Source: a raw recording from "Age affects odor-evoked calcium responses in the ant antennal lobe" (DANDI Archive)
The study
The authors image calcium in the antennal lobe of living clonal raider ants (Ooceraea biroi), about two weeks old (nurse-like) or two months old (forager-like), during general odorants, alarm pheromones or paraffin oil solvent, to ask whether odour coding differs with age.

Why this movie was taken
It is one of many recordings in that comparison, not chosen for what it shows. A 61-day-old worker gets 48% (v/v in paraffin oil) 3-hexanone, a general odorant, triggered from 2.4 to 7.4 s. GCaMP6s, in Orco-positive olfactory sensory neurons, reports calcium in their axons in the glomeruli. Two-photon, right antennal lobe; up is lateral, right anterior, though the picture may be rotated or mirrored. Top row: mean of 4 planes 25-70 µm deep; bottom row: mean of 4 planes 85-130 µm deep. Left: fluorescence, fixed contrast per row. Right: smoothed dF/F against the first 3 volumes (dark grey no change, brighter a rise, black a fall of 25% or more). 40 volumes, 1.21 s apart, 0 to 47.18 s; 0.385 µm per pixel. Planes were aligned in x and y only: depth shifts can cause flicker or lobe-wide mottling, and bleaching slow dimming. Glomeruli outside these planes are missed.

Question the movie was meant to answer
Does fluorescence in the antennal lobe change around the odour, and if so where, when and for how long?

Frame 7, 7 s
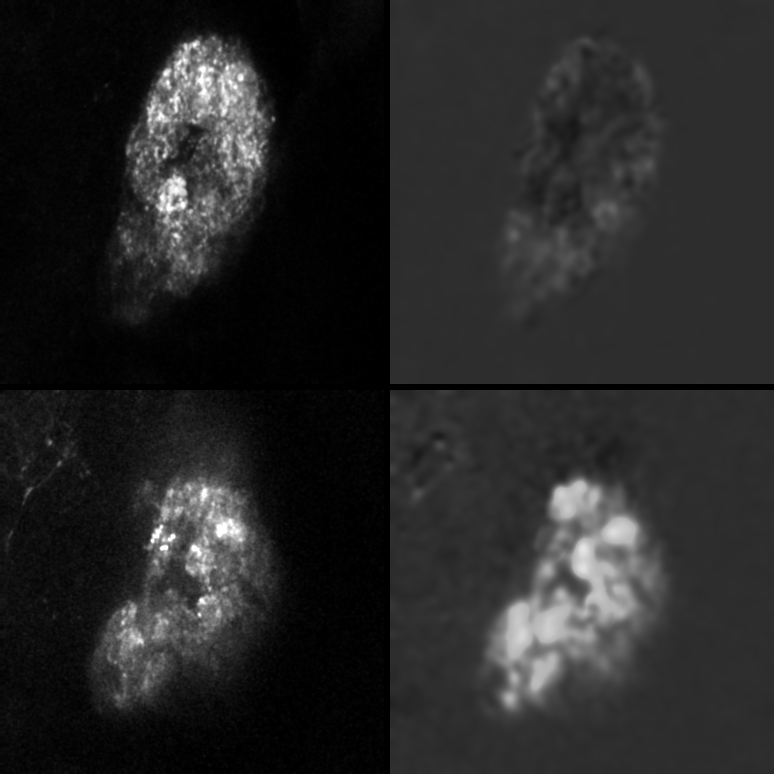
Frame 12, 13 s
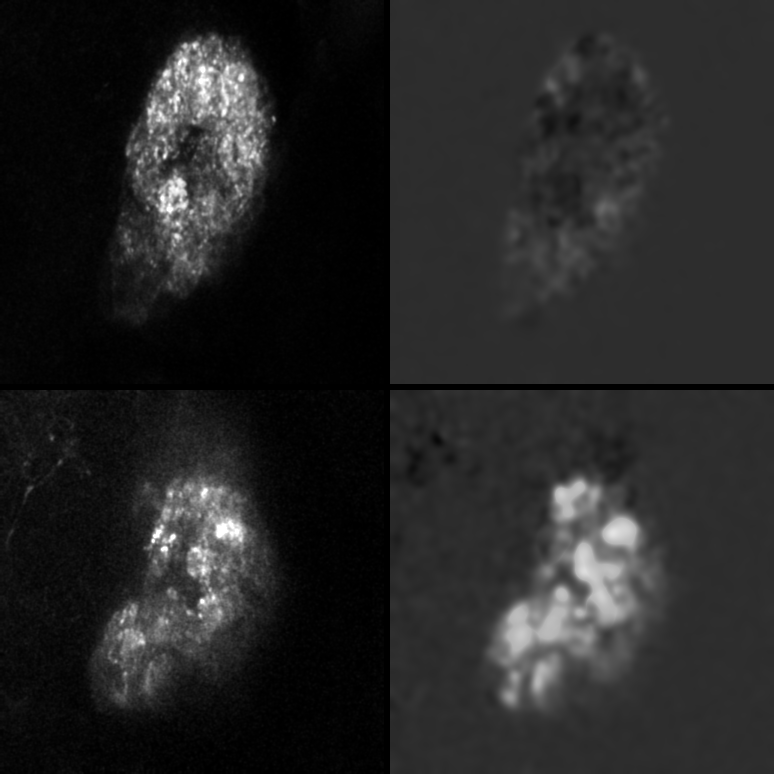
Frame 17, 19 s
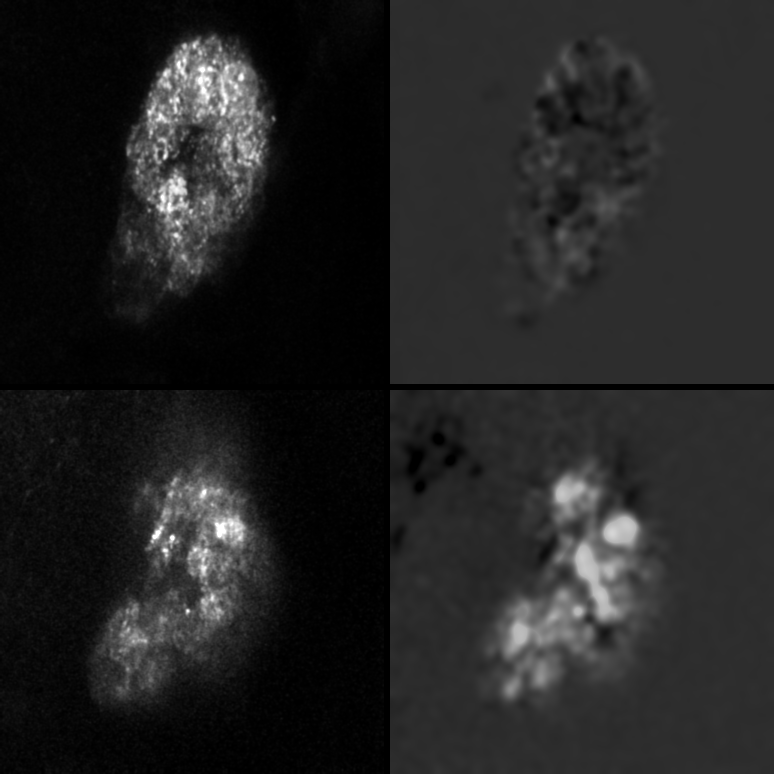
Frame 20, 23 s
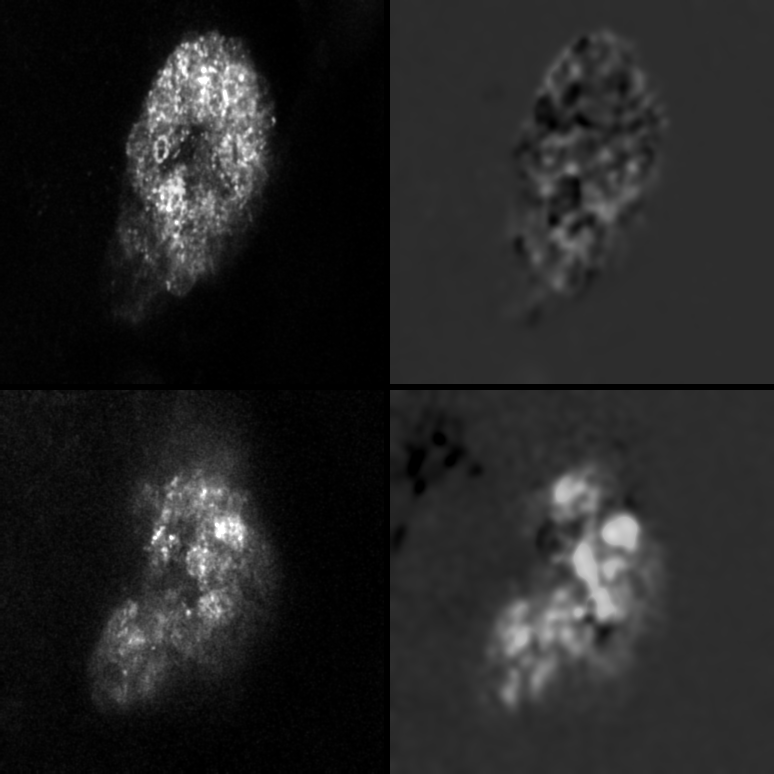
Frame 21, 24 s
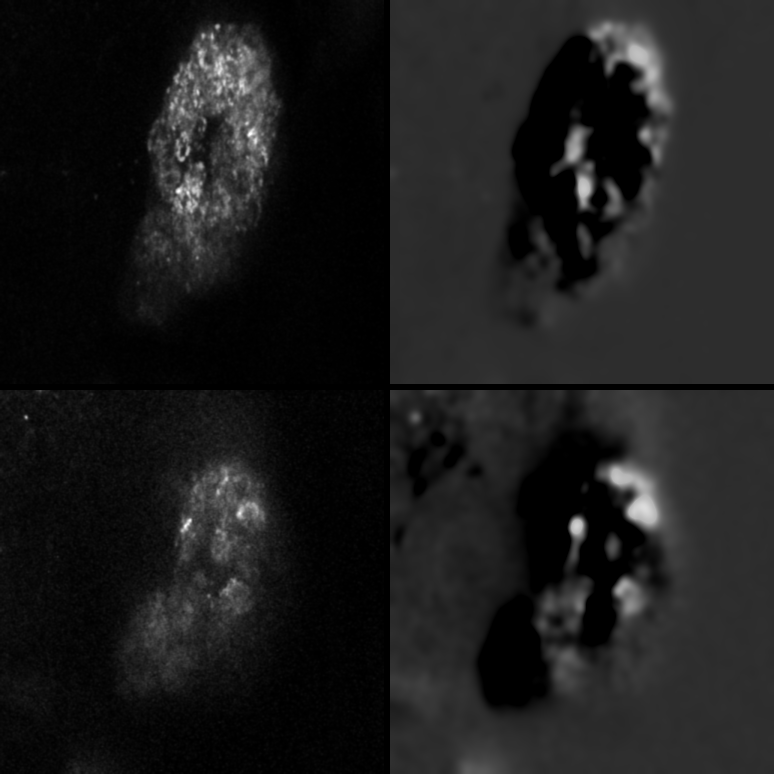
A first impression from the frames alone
Sensory input to one glomerulus outlasts a 5 s odour pulse by at least 16 s, and probably by about 40 s. Seen: the compact glomerulus is strongly raised by 7 s, barely changes up to 23 s (almost 16 s after the pulse), and is raised again at its own site each time the lobe resettles, up to the last volume. Known: GCaMP6s decays over seconds at most, so indicator decay alone should have lowered the signal more. Inference: residual ketone in the air or in the sensilla, receptors that deactivate slowly, or continued firing holds calcium up; indicator or display saturation could flatten the early plateau. The summary reports a matching long response in a second recording of the same ant. From 24 s its strength is confounded by movement and depth.

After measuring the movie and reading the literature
One glomerulus stays bright long after odour
In both recordings of one old ant given a nominal 5-second puff of a strong ketone, one smell-processing unit stayed almost fully bright for about 16 seconds after the puff while most, but not all, neighbouring units faded; why it did so was not tested.

The decisive tests of cause could not be run: there was no solvent movie, no odour measurement at the antenna, no lower dose and no depth registration. What follows is about fluorescence in one ant.

Orco-positive sensory axons in the deep antennal lobe of this 61-day-old ant respond broadly to 48% 3-hexanone. A compact glomerulus near the outer edge (G) brightens with the odour and then hardly fades: +136% at 8 s, +122% at 23 s, about 16 s after the nominal end of the pulse. Never-clipped pixels keep 94% of the early rise, so display saturation is not the reason. Most neighbours lose nearly half over the same time (median ratio 0.57 of 15 maxima). G is not alone, because a posterior glomerulus also persists.

The averaging of planes matters. G is smaller than the spacing between planes, so a shift in depth alone could change it. In the main movie its fine texture changes during the plateau (r 0.71), and a marker in the lobe drifts from +26% to -1%. The main movie by itself is therefore not clean. From 24 s the lobe jerks; settled volumes show +103% at 31 s and +50% at 46 s, a declining tail of uncertain size.

The second 3-hexanone recording of this ant is the stronger evidence. G is +231% at 8 s and +229% at 27 s while the central glomerulus goes from +176% to +70%. There G's texture is preserved (r 0.96) and the marker stays within 12% of baseline to 31 s. After that the marker fades too. Count: 2 of 2 recordings, one ant. G could not be matched in two other ants.

The cause is open. Other responding glomeruli also decay over about 15-30 s, which suggests that odour lingers, with G's input near its ceiling. One decaying stimulus read with different sensitivities fits all five glomeruli of the main movie, but fits the second movie less well, failing at one persistent site. Slow receptor termination or continued firing would look the same. Drosophila Or42b neurons can fire for minutes after half a second of particular odorants.

The source paper already notes that the 3-hexanone response in the alarm-sensitive glomerulus PGb declines more slowly in old than in young ants. Whether G is PGb cannot be told without the figures. What is left as new is only the contrast with neighbours in the same lobe. The finding is real in this ant, but it is probably a further instance of a recognised effect.

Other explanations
1) Slow receptor termination, continued firing or slow calcium clearance in G's axons, about 27%. For: glomeruli sharing one odour plume differ, repeatably in this ant; Drosophila precedent. Against: no spikes recorded; high sensitivity to residual odour predicts the same difference. 2) Depth drift, about 13% as main cause of the plateau, likely contributor in the main movie and after 31 s. For: 8.5 um glomerulus against 15 um plane spacing; main-movie texture change (0.71), marker decline from +26% to -1%, upper-left loss of 49% by 23 s; late marker loss of 30-41% in main and 30-48% in other6. Against: other6 holds the plateau with texture r 0.96 and marker within 12% to 31 s; top-row correlation is 0.96 or more to 23 s in both movies. 3) Indicator saturation, about 7%: C reaches higher dF/F in the main movie yet fades, but in other6 G is the higher, so not excluded. 4) Display clipping, about 3%: excluded as the source of the plateau.

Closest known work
Nearest: PMC11265976 (opened): same dataset, odour and dose; slow decline of 3-hexanone response in PGb of old ants. Different: G not identified as PGb; the comparison with non-alarm neighbours in the same lobe is not in the text read. Left as new: only that within-lobe contrast, in one ant. PMC4735300 (opened): Drosophila Or42b fires tonically for nearly 220 s after 0.5 s methyl propionate; same odour- and receptor-specific outlasting, but spikes, fly, no ketone. PMC5960692 (opened): fly sensory axons show on, off and prolonged calcium responses; most positive ones reach baseline within a 20 s recording with a PID-verified pulse. PMC3499765 (opened): time course depends on receptor type in fly sensory neurons; no long plateau in passages read. PMC4994068 (abstract only): high odour intensity gives sustained peripheral responses, curtailed at terminals.

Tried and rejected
Tests that could not be run: solvent control, odour at the antenna, spikes, lower dose, 3D registration. Display clipping (rejected). Repeated frames (none seen). Uniqueness of G (rejected). Plane averaging: 4 planes at 15 um are averaged with x-y alignment only, so depth shifts alone could raise or lower an 8.5 um glomerulus; this could have shaped the main-movie plateau and the late tails, but not readily the other6 plateau. Propionic acid as negative control: G-to-surround 1.55-1.91 in settled volumes against 2.2-2.6 in the main movie from 8 s on at the volumes listed, confounded by depth; it also rises from 1.55 to about 1.8-1.9, so a propionic acid response is not excluded. Young-ant 4-methyl-3-heptanol movie: no obvious lasting rise by eye only; age, odour and dose differ. Matching G across ants (failed). Shared-stimulus model: fits the main movie, only weakly supported in other6. Displaced volumes (24-25, 28-29, 34 s) not used.

